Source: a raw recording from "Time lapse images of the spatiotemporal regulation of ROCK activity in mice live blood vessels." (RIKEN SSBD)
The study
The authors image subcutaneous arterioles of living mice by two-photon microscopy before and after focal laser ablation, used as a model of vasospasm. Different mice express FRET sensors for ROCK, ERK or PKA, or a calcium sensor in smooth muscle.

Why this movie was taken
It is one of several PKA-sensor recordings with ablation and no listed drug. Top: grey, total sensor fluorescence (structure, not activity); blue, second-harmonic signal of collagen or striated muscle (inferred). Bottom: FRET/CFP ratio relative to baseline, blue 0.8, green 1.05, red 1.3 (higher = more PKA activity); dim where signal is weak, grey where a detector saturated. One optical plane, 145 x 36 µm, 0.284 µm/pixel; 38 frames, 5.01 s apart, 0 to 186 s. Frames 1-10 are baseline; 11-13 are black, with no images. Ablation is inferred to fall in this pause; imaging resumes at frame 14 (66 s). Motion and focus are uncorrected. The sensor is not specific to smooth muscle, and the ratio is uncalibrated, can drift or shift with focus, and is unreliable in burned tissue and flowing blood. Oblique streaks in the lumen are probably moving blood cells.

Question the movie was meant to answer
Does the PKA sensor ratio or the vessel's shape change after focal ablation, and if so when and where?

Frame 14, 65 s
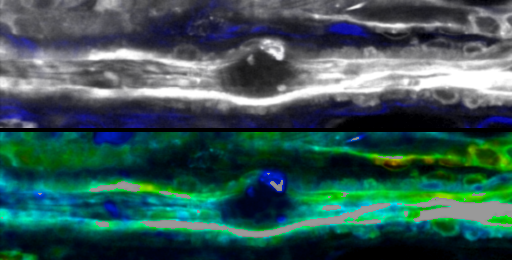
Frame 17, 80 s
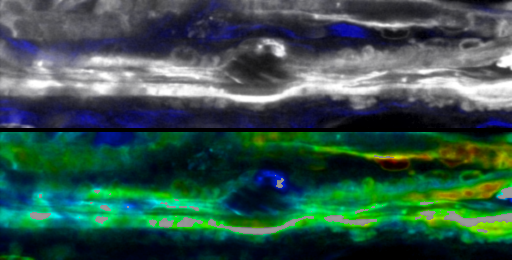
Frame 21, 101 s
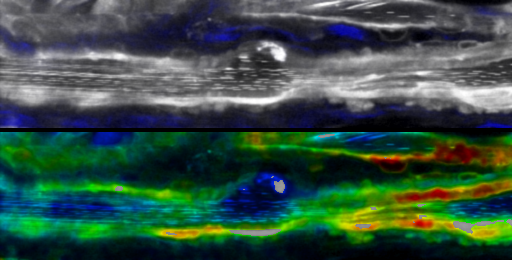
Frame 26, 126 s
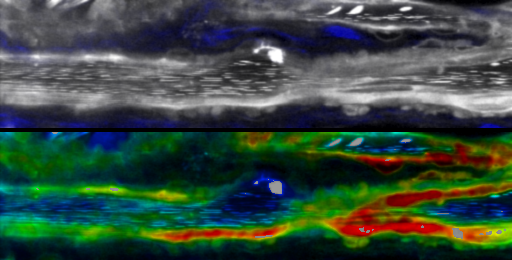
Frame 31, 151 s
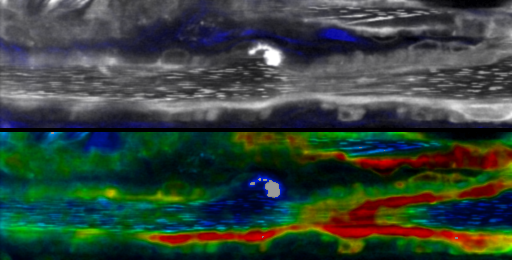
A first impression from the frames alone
PKA ratio rises in discrete lining segments with sharp, stationary ends, as if cell by cell. Frames: on the wall opposite the injury, the high-ratio stretch ends abruptly inside the first-opened arm. That end stays in about the same place from roughly 101 to 186 s while the stretch becomes more intense. Beyond it, the same continuous wall stays near reference. In the lagging arm, the lining facing the neighbour also shows separate high segments with a gap between them at about 131-156 s. The segment opposite the injury is a few tens of micrometres long. Knowledge: endothelial cells in arterioles are long and aligned with flow, so this length could be one or a few cells. Inference: neighbouring lining cells may differ in cAMP/PKA response, with little equalisation across junctions. A smooth drift or bleaching trend would not easily give fixed steps in one wall. The baseline already showed a coarser low/high division along this wall, so responsive cells may have been different before injury.

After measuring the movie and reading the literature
PKA signal rises in patches along vessel lining
After a laser injury to a small artery in a living mouse, a PKA activity sensor rose in roughly 35-micrometre stretches of the inner wall with fixed ends, but most such ends (17 of 22 counted in four movies) lie where the thin inner line dims or blurs, so they are not shown to be borders between responding and non-responding cells.

First, what is missing. Proving that lining cells respond one by one needs cell borders, focus in depth and unclipped ratios, and none exists here. The test that could be run, whether stretch ends coincide with loss of the inner line, came out mostly against cell borders: 17 of 22 ends in eight walls of four movies coincide, where about 8 would by chance.

What is seen: an arteriole wall has a thin inner line, probably endothelium, and outer bumps, probably muscle; neither is labelled. On the wall opposite the injury two high PKA-ratio stretches of about 35 um appear, with a lagging gap at the narrowest point. The left end stays at 147-156 px through frames 21-33 and later drifts about as much as the wall does, so it is fixed in tissue. Equally bright pixels late in the movie read 1.04 on one side and at least 1.30 on the other, so saturation alone does not explain it.

What weakens the cell reading: all 4 of 4 ends counted in that wall coincide with a fall in line contrast or brightness. Before injury the line ran sharply through the low region; afterwards it is weak or absent there. The line gained more ratio than tissue just outside it in 5 of 6 measurable walls. A vessel that has constricted and shifted in one optical plane could therefore turn a lining-specific rise into apparent segments. Spatial smoothing and display clipping also shape the edges.

What goes against this account: 5 of 22 ends do not coincide with loss of the line; 3 of 8 walls do not beat a shift null; the upper wall here shows no larger gain in the line; and two stretches with similar contrast read 1.05 and 1.27. A real cell end could also change brightness. Regional differences of 5-8% were present before injury along a sharp line, although graded. So cell-group differences remain possible.

Cause is untested. The ratio was already rising before ablation, from 0.04 per minute at the left to 0.19 at the right, and saturation hides the first seconds. Strong, clear stretches occur in this movie and 1 of 3 others, of the same date.

Patchy endothelial sensitivity is already known for calcium (PMC4836367). Stable PKA patches in vivo would be the new part, but are not established. The source paper was not found.

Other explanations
1. Groups of neighbouring lining cells truly differ in PKA response: about 0.25. For: tissue-fixed end, difference at matched brightness, baseline regional difference on a sharp line, 5 of 22 non-coinciding edges, baseline level and slope predicting later level in main lower wall (rho 0.71, 0.64; neighbouring columns not independent). Against: 17 of 22 edges coincide with loss of the line, 4 of 4 in the claimed wall; baseline graded; baseline slope v later gain is 0.56 in main lower but -0.14 to 0.44 in the other 7 walls.

2. Detector saturation and its recovery: about 0.1 as main cause. For: saturated pixels filled parts of the high stretches in frames 14-25 and depress early ratios. Against: the rise continues after; matched-brightness gap >=0.25.

3. Pre-existing or imaging-driven trend rather than injury response: about 0.4, for timing only; it can coexist with any spatial account. For: baseline already rises; in main upper the post-injury slope is not steeper (0.06 v 0.09/min). Against: main lower 0.20 v 0.12 and both 200626_008 walls are steeper after, confounded by saturation.

4. Fold overlap: plausible for the 275-320 px gap (inferred), not for the left end, which lies in an open arm.

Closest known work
Nearest opened: PMC4836367 (passages). In intact pressurised arteries endothelial cells differ widely in acetylcholine sensitivity and cells of like sensitivity cluster. Same: patchy endothelial responses in groups. Differs: calcium, ex vivo, single cells resolved; here PKA, in vivo, after injury, side-on. Left as new, if real: stable PKA patches in a living arteriole lining. That is not established here.

PMC7383902 (opened): review of FRET-mouse two-photon work; PKA lower in tumour than normal endothelium; PKA activates in platelets during thrombus formation. Same sensor family; no patchy arteriole lining in the passages read.

PMC4196583 (passages opened): in vivo cGMP FRET in mouse vessels; notes signals are hard to assign to specific vascular cell types, the same limit as here.

PMC13320711 (abstract only): heterogeneous Ca2+ activity between skin capillary endothelial cells in vivo. Not PKA, not arteriole.

PMC13616743 (abstract only): in vivo arteriolar cGMP FRET; no segment borders in the abstract.

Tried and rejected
- Brightness or saturation alone as the cause of the step: rejected by brightness matching.
- A spreading wave at the left end: it does not advance relative to the wall.
- A fixed left-right shading pattern: not shared by other movies.
- Baseline slope predicting later gain as a general rule: not general.
- Matching cells across the pause failed.
- Outer tissue could not be measured in 200522_012 (too dim, n=0).
- The 22 edges depend on a chosen threshold (0.08 over 16 px) and on windows that leave out the injury and thrombus; other thresholds were not tried.

